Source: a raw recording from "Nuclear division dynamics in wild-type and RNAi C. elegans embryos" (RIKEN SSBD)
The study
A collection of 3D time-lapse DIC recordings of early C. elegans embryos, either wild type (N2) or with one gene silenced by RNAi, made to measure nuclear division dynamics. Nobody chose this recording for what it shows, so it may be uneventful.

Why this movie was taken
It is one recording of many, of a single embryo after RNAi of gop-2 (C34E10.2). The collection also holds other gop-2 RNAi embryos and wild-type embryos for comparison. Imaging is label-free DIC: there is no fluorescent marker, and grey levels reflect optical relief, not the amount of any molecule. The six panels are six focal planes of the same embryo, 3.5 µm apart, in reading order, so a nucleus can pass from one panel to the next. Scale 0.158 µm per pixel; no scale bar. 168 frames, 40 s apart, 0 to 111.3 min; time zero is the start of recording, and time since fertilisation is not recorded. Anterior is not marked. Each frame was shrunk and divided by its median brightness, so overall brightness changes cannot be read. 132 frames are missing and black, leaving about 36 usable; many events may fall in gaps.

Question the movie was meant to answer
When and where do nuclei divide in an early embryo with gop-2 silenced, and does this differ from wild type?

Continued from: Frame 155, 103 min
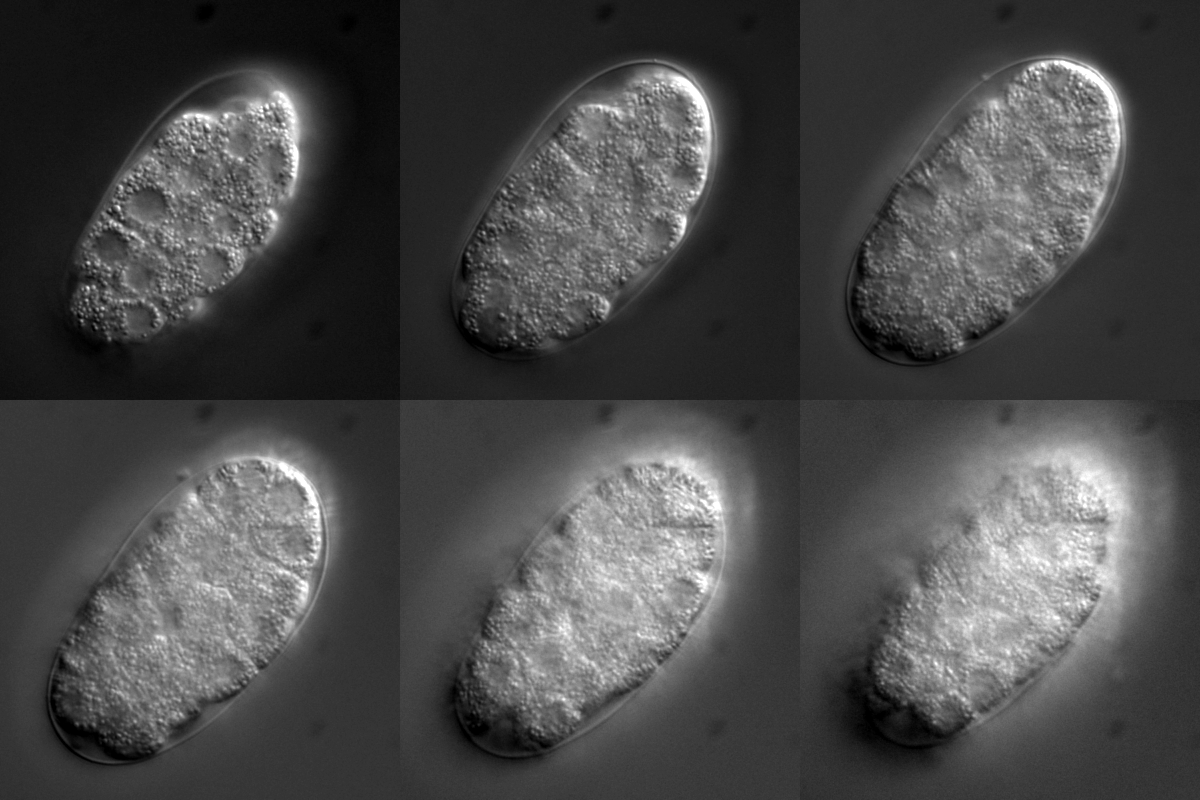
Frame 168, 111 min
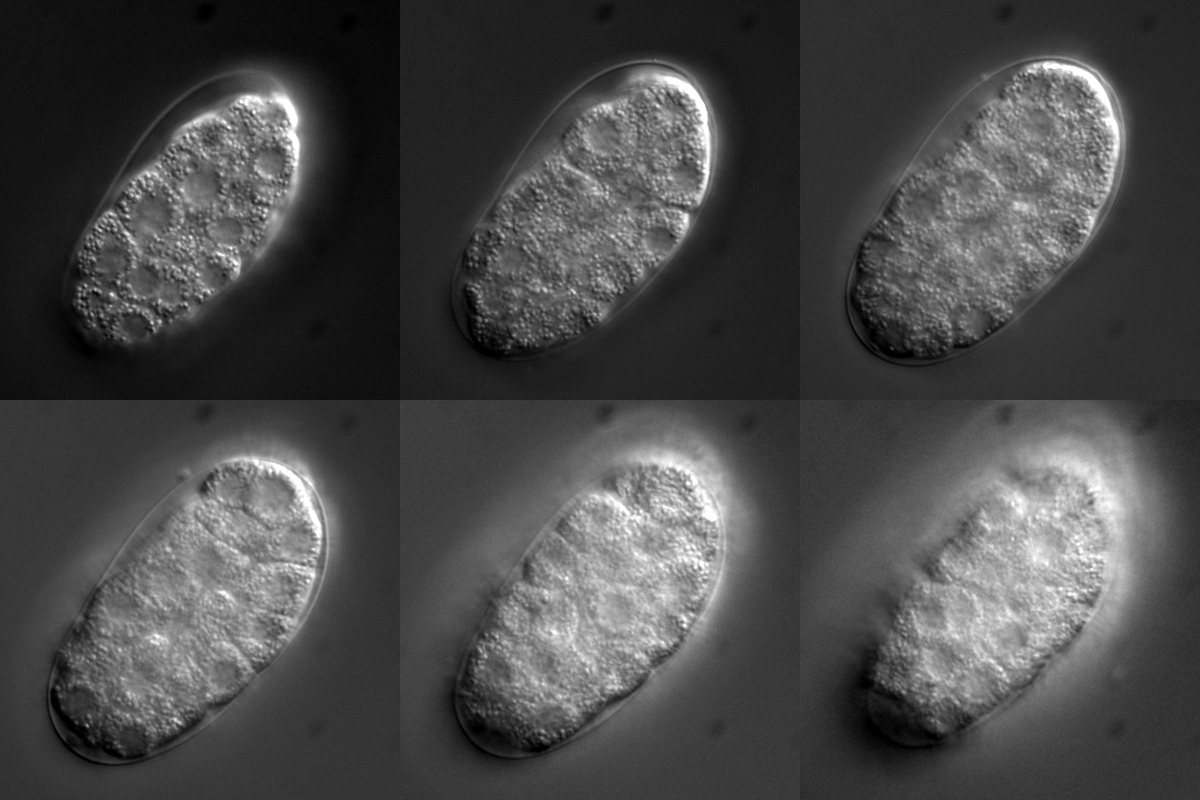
The embryo has returned mostly to interphase after the latest AB round, with cells rebuilding nuclei and flattening together. Nuclei across the upper surface and at several internal levels are larger or clearer than at 103 min, fitting nuclear import after envelope closure. The stepped ventral surface near the posterior end has smoothed while staying withdrawn from the shell, probably as cortical tension falls and adhesive contacts spread.

Near the posterior end, the boundaries seen at 103 min have sharpened in a middle plane, and by 111 min distinct nuclei lie on either side. These may be late-dividing cells of the posterior lineages, but their parentage cannot be traced. The large ventral nucleus in the uppermost plane has stayed intact throughout, supporting a slower-cycling cell, probably an MS descendant. No cell can be followed moving inward, so gastrulation remains unconfirmed.

The embryo ends in the probable 40-cell range, about 97 min after first cleavage, broadly as in wild type. These frames show no obvious gop-2 arrest or polarity defect, but the gaps could hide modest timing changes, and weak knockdown cannot be excluded.

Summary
The zygote became a multicellular embryo by cleavage without growth, halving cytoplasm as nuclei cycled between interphase and mitosis. A deep pseudocleavage furrow (0–3 min) relaxed as the pronuclei met (5 min) and centred (7 min). An asymmetric first division followed, with larger AB at the polar-body end and smaller P1 opposite by 14 min. AB divided first (27 min) and P1 followed, giving four cells by 30 min. ABa and ABp entered mitosis together at about 40 min, EMS and P2 had probably divided by 52 min, and the AB round starting at 53 min gave about 12 cells. MS and E had probably divided by 69 min. The next AB rounds began at about 71–73 min and between 91 and 97 min. P3 probably divided between 73 and 77 min and the MS daughters between 81 and 88 min, while a probable E daughter stayed undivided until at least 91 min. The embryo ended with perhaps 40 cells or more at 111 min. Identities after 58 min rest on position and timing, because lineages were lost in the gaps.

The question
Partly answered. First cleavage (14 min), AB before P1 (27–30 min) and paired ABa/ABp mitosis (40–45 min) establish early order, timing and position. From first cleavage to AB division took about 13 min, and the next two AB rounds followed about 13–14 min apart. Two wild-type recordings of the same collection gave roughly 11–14, 13–14 and 15–17 min for the same three intervals, so no slowing shows at this resolution. The next interval, about 16–20 min, also overlaps one of those embryos. Unequal cleavage, the four-cell rhombus, left–right skew and the lag of MS, E and P3 behind AB match those wild types too. No gross gop-2 defect is visible, but knockdown was not measured, most frames are missing, temperature is unknown and the comparison is a handful of embryos read by eye. Differences of a few minutes or in late spindle positions remain open.

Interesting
1. Left–right skew has normal handedness. With anterior at the polar-body end and ABp dorsal, the first planes hold the right side if they are nearest the viewer and the image is unmirrored. The first-plane AB daughters lie posterior to their deeper sisters, by about 4–5 µm at 45 min and 12 µm at 52 min. A wild-type embryo lying the same way shows the same offset, so the conclusion does not depend on knowing whether the image is mirrored, provided both were recorded alike. In wild type, chiral cortical flow skews ABa and ABp as they divide [PMC7394549]. Confidence is moderate; compare more gop-2 embryos.

2. A slow E lineage: large ventral nuclei survived the 73 min AB round. Two, probably MSa and MSp, divided by 88 min; another, probably an E daughter, was still crisp at 91 min. This fits wild-type cycles of 22–24 min for MS daughters and 40–42 min for Ea and Ep [PMC4152275], suggesting EMS asymmetry survived. Confidence is low to moderate; a nuclear marker with full lineage tracing would settle it.

3. Pseudocleavage depth: at 0–3 min the furrow looks almost complete in the last planes yet regresses. A wild-type embryo and a second gop-2 embryo furrow comparably deeply, so this is not evidence of excess contractility; planes grazing the surface exaggerate it. Measure furrow depth in both groups with a membrane marker.

4. Centrosome asymmetry: at 14 min AB's aster clearing is round and P1's is flattened. This probably reports stronger posterior cortical pulling, as in wild type. Confidence is moderate; test with labelled centrosomes, spindle severing and GPR-1/2 depletion.

